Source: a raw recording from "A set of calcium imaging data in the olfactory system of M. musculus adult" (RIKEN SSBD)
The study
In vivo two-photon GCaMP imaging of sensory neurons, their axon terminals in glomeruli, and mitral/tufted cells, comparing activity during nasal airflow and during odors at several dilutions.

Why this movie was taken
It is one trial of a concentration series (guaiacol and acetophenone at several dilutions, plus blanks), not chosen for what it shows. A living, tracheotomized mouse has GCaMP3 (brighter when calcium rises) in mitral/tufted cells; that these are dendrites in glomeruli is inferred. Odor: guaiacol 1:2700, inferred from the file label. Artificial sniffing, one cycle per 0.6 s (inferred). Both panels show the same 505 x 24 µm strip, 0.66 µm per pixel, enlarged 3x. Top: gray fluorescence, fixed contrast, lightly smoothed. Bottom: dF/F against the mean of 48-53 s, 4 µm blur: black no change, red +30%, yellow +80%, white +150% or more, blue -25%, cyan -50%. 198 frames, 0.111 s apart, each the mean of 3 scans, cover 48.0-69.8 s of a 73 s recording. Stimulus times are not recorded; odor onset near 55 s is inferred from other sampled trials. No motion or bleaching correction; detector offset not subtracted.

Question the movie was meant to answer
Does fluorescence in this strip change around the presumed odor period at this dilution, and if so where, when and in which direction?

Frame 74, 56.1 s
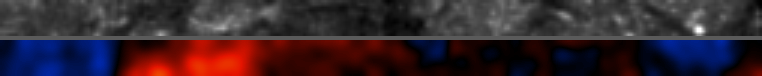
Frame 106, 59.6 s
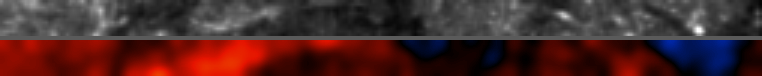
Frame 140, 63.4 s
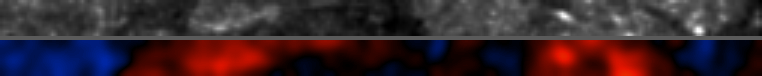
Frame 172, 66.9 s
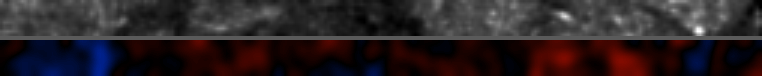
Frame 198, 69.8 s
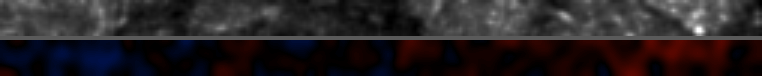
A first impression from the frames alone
A second stretch switches on within about a sniff of the end tufts switching off. Frames: at 61.1 s the second stretch has only patchy weak signal. At 61.6 s it is broadly raised while the end tufts have gone below baseline, and by 62.3-63.4 s the two have opposite signs. Notes: the blank lacks this step, and trials at 1:300 and 1:100 show it larger at the same moment. Inference: a true off-response, release from lateral inhibition, or slow receptor input. The two stretches are some 300 µm apart with the little-changing textured stretch between them, so a link would need long-range interglomerular inhibition (short-axon cells, for example) or a shared odor-offset signal.

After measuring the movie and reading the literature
A weak odor response grows when odor stops
In all three guaiacol trials examined, one patch of presumed mouse olfactory-bulb output dendrites brightened for seconds at about the time the smell seems to end, while a patch about 350 µm away went dark; what causes this, and whether the two patches are linked, was not tested.

What could not be tested comes first: no valve times, varied durations, drug block, sensory-axon imaging, depth measure or repeat trials exist here. Cause and mechanism are therefore untested, and the claim covers one strip in one mouse.

During guaiacol 1:2700, a patch of presumed mitral/tufted dendrites between the textured tissue and the bright spot is weakly active, then grows abruptly at about 61.3 s. Sniff-averaged dF/F goes from about +0.05 to +0.19, with a baseline SD of 0.014. At nearly the same time the end tufts, about 350 µm away, fall below baseline.

The blank also shows a rise in this patch, +0.094, but as a return from suppression shared with both neighbours. Relative to those neighbours the patch gains +0.102, +0.099 and +0.099 at 1:2700, 1:300 and 1:100, and +0.004 in the blank: 3 of 3 guaiacol trials, 0 of 1 blank. This survives either neighbour as reference, shifts of the assumed offset and use of gray units; image shift explains almost none of it. It weakens at 1:100, to 0.030, if the distant first stretch is the reference, because that stretch also rises. About 40% of the main step map matches ordinary baseline fluctuations, so part of it is a broad shared component.

Whether the step grows with concentration depends on the measure: near-equal in dF/F, shrinking in gray units, growing in a fitted model. What clearly grows is how long activity lasts.

A link from the end tufts alone is not well supported. At 1:300 the patch ramps during odor as at 1:100, although the end tufts stay strong in one and decay in the other. Their fall varies from 0.20 to 0.51 with similar local steps, and in the blank the patch rises almost without them. A counterexample in its favour is 1:100, where the two anticorrelate at -0.97 during odor.

My preferred account, at about 45%, is that stimulus end lifts suppression while guaiacol-driven activity lingers. The dose-dependent tail and the suppression seen even in the blank fit. Against it, the neighbours rise less in guaiacol than in the blank, so uniform release cannot explain the local part. Receptor-level rebound remains open; acetophenone carry-over is unlikely.

The nearest paper opened, PMC13066794, already reports persistent post-odor activity in mouse mitral/tufted glomeruli, anticorrelated with the odor response, and suggests release from inhibition. What remains new is small: one patch that is weakly ON and then grows at offset across a dilution series. The source paper could not be found.

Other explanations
1. Release from inhibition coming specifically from the end tufts (about 12%). FOR: opposite signs within about a sniff; at 1:100 the two anticorrelate during odor (-0.97). AGAINST: at 1:300 the second stretch makes nearly the same ramp (0.01 to 0.17) while the end tufts stay at 0.42-0.50 (correlation -0.04); at 1:2700 the correlation is +0.21. At 1:100 the end tufts were already near 0.1 by 60-61.2 s, yet the step occurs. End drops of 0.51, 0.27 and 0.20 go with local dF/F steps near 0.10. In the blank the second stretch rises with almost no change in the end tufts (-0.05). The fitted rise precedes the end fall by 0.25-0.30 s in 2 of 3 guaiacol trials and follows it by 0.32 s in the third; GCaMP3 decay makes order weak evidence. Not excluded.

2. Opposite direction: still-active patches suppress the end tufts (about 10%). FOR: end tufts are at -0.21 to -0.24 while acetophenone drives the second stretch, and about -0.17 during the after-activity. AGAINST: does not explain the step up; end adaptation or undershoot fits equally well.

3. Receptor-level effect, e.g. sensory neurons blocked by guaiacol and rebounding (about 15%). FOR: early dip and slow ramp. AGAINST: dF/F step nearly equal over a 27-fold dilution range, though the fitted step does grow with dose. No sensory-axon recording.

4. Acetophenone pushed out at valve closure (about 5%). FOR: the same patch is strongly acetophenone-responsive. AGAINST: the textured stretch, also strongly driven by acetophenone, lacks the local step; so does the blank numbered directly after that trial.

5. Broad flow- or valve-related change only (about 5%). FOR: the blank has a +0.094 rise, and baseline fluctuation pattern explains R2 0.41 of the main map. AGAINST: no local part in the blank.

6. Depth shift, motion or processing (about 5%). FOR: no depth measure exists. AGAINST: local in-plane shift at most 0.18 column, about 0.4 µm; shift gradients explain R2 0.01 or less of the step map; the patches move in opposite directions.

7. Changed sniffing (under 3%). AGAINST: period about 0.60 s throughout; airflow amplitude not recorded.

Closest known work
NEAREST, PMC13066794 (opened by passages): mouse M/T glomerular dendrites, two-photon GCaMP6f, 5 s odors. SAME: glomerular activity after odor end is anticorrelated with the odor response, persists, and is suggested to reflect release from local inhibition. DIFFERS: nearly mutually exclusive ON and OFF ensembles; acetophenone and eugenol among its odors, not guaiacol. LEFT AS NEW: only that one patch is weakly ON and then grows at offset, with a dilution series and a blank, under artificial sniffing.

PMC3578271 (opened by passages): OFF-responding juxtaglomerular neurons, tested with three odor durations. SAME: calcium rise at offset. DIFFERS: other cells; it has the duration test missing here.

PMC4219419 (opened by passages): occasional mitral-cell off-responses and responses that keep rising during long stimuli. DIFFERS: single cells.

PMC6397952 (opened by passages): M/T spiking to concentration decrements, scaling with the step. DIFFERS: spikes; here dose scaling depends on the measure.

PMC11908152 (opened by passages): M/T glomeruli with non-monotonic dose-response explained by interglomerular inhibition. DIFFERS: I saw no offset analysis in the passages read.

PMC3610170 (opened by passages): warns that offset responses can come from sniff bursts in awake mice; sniff period here is constant.

PMC6175855 (opened by passages): a few mitral-cell signals outlast light stimulation of one glomerulus. DIFFERS: no odor-offset rise.

Patterson et al. 2013, on odor afterimages, is cited in PMC13066794 and was not opened.

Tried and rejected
The pairwise end-to-second link was tested by ramps, step sizes and timing across dilutions and was not supported, though not excluded. Motion was tested by registration and by regressing the step map on image gradients. Registration fails in the acetophenone trial, where signal itself changes the image, so it was not used there.

Could processing make it? Colour inversion: the gray panel shows the same change. Baseline division: in gray units the second stretch rises 0.036-0.053, against 0.006-0.027 in each neighbour, in guaiacol; in the blank it rises 0.023 against 0.023 and 0.035. Undetected detector offset rescales dF/F by region and trial, so amplitudes between regions and trials are not comparable. Three-scan averaging and 0.6 s smoothing can blur order within a sniff but not create a step lasting seconds. The 48-69.8 s excerpt hides full recovery at 1:100 and 1:300. No repeated frames; about 0.1% of gray pixels at or above 250.

A fixed clock time is not ruled out: fitted times differ by up to 0.44 s across three trials. The sliding local-step statistic finds odor onset in guaiacol (0.10-0.18) and stays at or below 0.04 before it; ordinary late decay reaches 0.087 in absolute size. Choice of reference matters: the first stretch as reference weakens the local step at 1:100 to 0.030.

